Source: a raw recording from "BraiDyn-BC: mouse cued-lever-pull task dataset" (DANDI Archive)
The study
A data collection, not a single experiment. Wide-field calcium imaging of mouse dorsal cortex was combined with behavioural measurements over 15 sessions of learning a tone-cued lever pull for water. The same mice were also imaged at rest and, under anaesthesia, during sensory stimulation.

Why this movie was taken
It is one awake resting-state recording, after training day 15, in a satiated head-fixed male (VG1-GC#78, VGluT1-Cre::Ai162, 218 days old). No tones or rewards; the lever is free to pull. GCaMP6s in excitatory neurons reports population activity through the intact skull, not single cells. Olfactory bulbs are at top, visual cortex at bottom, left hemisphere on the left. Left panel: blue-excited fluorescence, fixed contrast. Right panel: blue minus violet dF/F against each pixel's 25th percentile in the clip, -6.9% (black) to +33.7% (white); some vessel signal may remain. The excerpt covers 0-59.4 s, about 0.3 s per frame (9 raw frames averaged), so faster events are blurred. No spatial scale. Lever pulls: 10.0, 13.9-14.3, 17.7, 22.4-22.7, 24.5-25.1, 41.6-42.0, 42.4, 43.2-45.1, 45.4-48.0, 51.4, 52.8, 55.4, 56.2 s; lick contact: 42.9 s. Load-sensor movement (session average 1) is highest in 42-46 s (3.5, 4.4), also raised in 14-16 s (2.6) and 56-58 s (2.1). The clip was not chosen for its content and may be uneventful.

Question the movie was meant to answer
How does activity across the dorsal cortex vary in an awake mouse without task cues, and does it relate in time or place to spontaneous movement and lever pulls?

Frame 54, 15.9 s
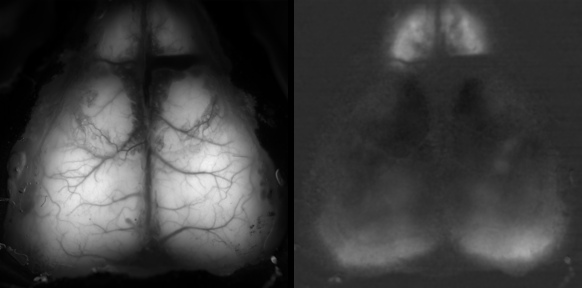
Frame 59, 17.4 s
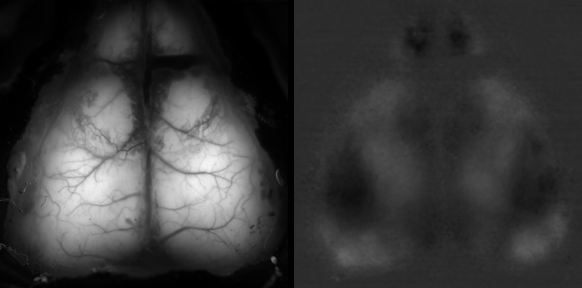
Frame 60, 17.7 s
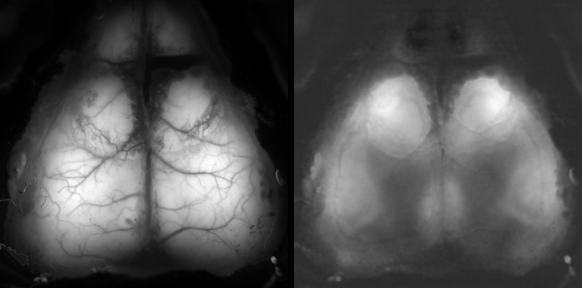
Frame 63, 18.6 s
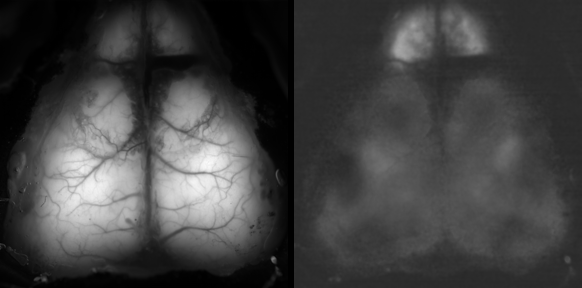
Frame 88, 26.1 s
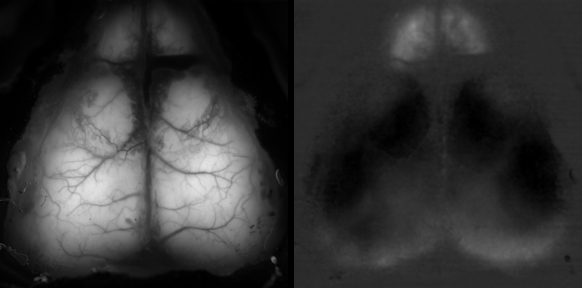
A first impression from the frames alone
Anterolateral frontal cortex is selectively depressed during limb-centred states, then bursts. Shown: frontal cortex is below reference while limb and parietal cortex are strongly active at 15.0, 44.1-45.6 and 55.8 s. In the last two cases the deepest part is a bilateral anterolateral patch and medial frontal cortex is spared. Each epoch is broken by an abrupt frontal and lateral burst within one frame (15.3, 46.2, 56.1 s). In other mice movement usually raises activity broadly, so a premotor-like area falling during the most vigorous movement is unexpected. Inference: body movement may suppress an orofacial or licking-related premotor zone, with rebound on release, or the burst may be a stereotyped end-of-movement facial action. Frontal cortex had not been strongly active before these dips, so local delayed blood flow from its own activity is a weaker explanation, though global arousal-related dilation remains possible.

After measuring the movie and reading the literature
Tongue-related frontal cortex goes quiet during limb movement
In two of four awake mice, a paired patch at the front of the cortex, where a licking-related area is expected, was dimmest while limb cortex was most active, but the cause is untested and the flash said to follow was not a reliable after-effect.

What could not be tested comes first: no spikes, face video, atlas registration or full-rate data were available, so cause and area identity are inferred.

The mouse cortex has a frontal zone tied to licking and facial action (ALM) and, further back, limb areas. The first reader saw the frontal zone go dark while limb cortex lit up, then burst.

The dark patch is there. At 15.0, 44.7, 45.6 and 55.8 s a bilateral patch is 3-4% below its 25th percentile while limb cortex is 14-30% above. The limb-high minus limb-low map has two negative spots, one per hemisphere, also in blue fluorescence alone.

The patch appears in 3 of 5 awake clips, 2 of 4 mice, and not under anaesthesia. Where present in other movies it is consistent: 6 of 6 and 11 of 11 limb bouts. Across all awake clips it is only 20 of 28 (21 of 28 blue-only), and the link of the patch to the load sensor runs from -0.82 to +0.53. So limb movement does not generally silence this zone.

Licking raises the zone in two clips, weakly in a third, and not at the single lick of the main movie; lateral cortex rises too. A licking-related zone is plausible, not proven.

Three parts of the claim fail. Dips as deep occur without current limb activity. The zone had been active in the 4 s before. Bursts are frequent, 18 peaks a minute, and a burst at limb offset stands out only in the main movie, on two bouts, and in none of four other awake clips. Rebound is not supported.

Blood flow is the serious rival. Reconstructed violet rises in the patch 1.2-1.8 s after limb activity in exactly the three clips with patches, and subtraction at least doubles the contrast. Published locomotion data show the same vascular map, but with frontal spiking rising (PMC6893036). Less blood should brighten blue fluorescence, yet blue does not rise. I infer a modest real fall, exaggerated by subtraction; blue-only late-bout tests pass in one clip and fail in the main movie and rec_16130693 (p 0.10, 0.22). The within-clip baseline makes "below reference" relative; averaging could blur bursts but not create two spots.

ALM neurons enhanced by licking and suppressed by forelimb pulling are known (PMC10255067), as is tongue-jaw cortex deactivation in a task (PMC8285666). The source paper has secondary motor cortex returning to baseline after a pull while limb areas stay raised. Left as new is the area-level resting patch. Ten searches of open papers cannot exclude a prior report.

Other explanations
(a) Haemodynamic/correction artefact makes most or all of the dip, about 30%. For: blue-only limb-high minus limb-low contrast is about half or less (main -1.4 versus -3.1%; rec_16130693 -2.5 versus -7.9%; rec_16131087 -1.5 versus -3.4%; shift p blue-only 0.21, 0.26, 0.07). Limb blue activity is followed 1.2-1.8 s later by an AL violet rise (r 0.52-0.71) in exactly the three clips with patches, not in the others (-0.25, 0.21). Residuals of per-ROI regression on violet make AL-limb r positive in all five awake clips (0.06-0.30). Against: the patches remain blue-only; a violet rise should mean less absorption and brighter blue, yet blue does not rise; several fitted slopes are negative (AL -0.32, limb -1.5), not a physical blood correction, so that test settles nothing.
(b) Active suppression with rebound, about 5%. Main movie offset burst p 0.022 on two bouts; four other awake clips p 0.62-1.0 with no excess.
(c) Bursts are brief independent facial/forelimb acts. They occur throughout, but AL near lever pulls is 12.7 versus 11.0% by chance, p 0.22. Facial cause untested.
(d) Undershoot after earlier AL activity, about 15%. Fits the main movie, and rec_16131087 where AL leads limb by about 0.9 s; poor fit to rec_16130693, where AL stays low through a 12.6 s bout.
(e) Motion, saturation, bleaching: unlikely. Averaging to 0.3 s could blur burst timing but not make a two-spot map; a one-minute excerpt and a within-clip 25th-percentile baseline do set what counts as below reference, so only the within-clip contrast is meaningful. Reduction to a dorsal surface view mixes depths and cannot separate cells from neuropil.

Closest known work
Nearest: PMC10255067 (opened): ALM recordings in head-fixed mice; pyramidal neurons include lick-enhanced/forelimb-pull-suppressed ones (31), licking is the preferred response and responses are weaker for forelimb. Same: area type and licking-over-limb preference. Differs: many neurons (96) rise for both; single units, no cortex-wide rest maps. Left as new: an area-level, bilateral patch that stays low during limb bouts, in 2 of 4 mice.
PMC8285666 (opened): transient deactivation of tongue-jaw cortex in wide-field and spikes, with causal manipulation. Same: orofacial cortex falls while other areas rise. Differs: trained delay task; there ALM rises and tjM1 falls.
PMC6893036 (opened): in locomotion limb cortex blood volume rises while frontal volume/flow is unchanged or falls, but frontal spiking RISES. Same: vascular map, fitting the violet signal here. Differs: opposite neural sign, which counts against a true calcium dip.
PMC10120783 (opened): wide-field locomotion; anterior M2 increases further at spontaneous stopping. Differs: no AL dip in the passages read.
PMC11136495 (opened): some neurons negatively correlated with walking; not an area-level dip.
PMC7617973, PMC12871110 (opened): ALM as a distinct premotor area; resting motifs; no matching dip in the passages read.
PMC12307678 (opened): see source paper.

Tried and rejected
Selectivity of dips for limb states: rejected for the main movie. Rebound at limb offset: not replicated in 4 of 4 other awake clips. Bursts locked to lever pulls: p 0.22. Instantaneous AL-limb anticorrelation in the main movie: r -0.05. Partial correlations with lateral cortex removed are negative in all five awake movies (-0.39 to -0.76) but get little weight, because removing a shared signal can create negative values. Per-ROI regression correction: sign flips, slopes unphysical. Display gamma was undone with exponent 1/0.8 because olfactory-bulb blue then matches the corrected trace (slope 0.98, r 0.998); violet is therefore reconstructed, not measured, and ROIs were placed by eye in each movie. Could not be run: full-rate alignment to load-sensor onset/offset, atlas registration, face video, spikes or inhibitory-cell imaging.

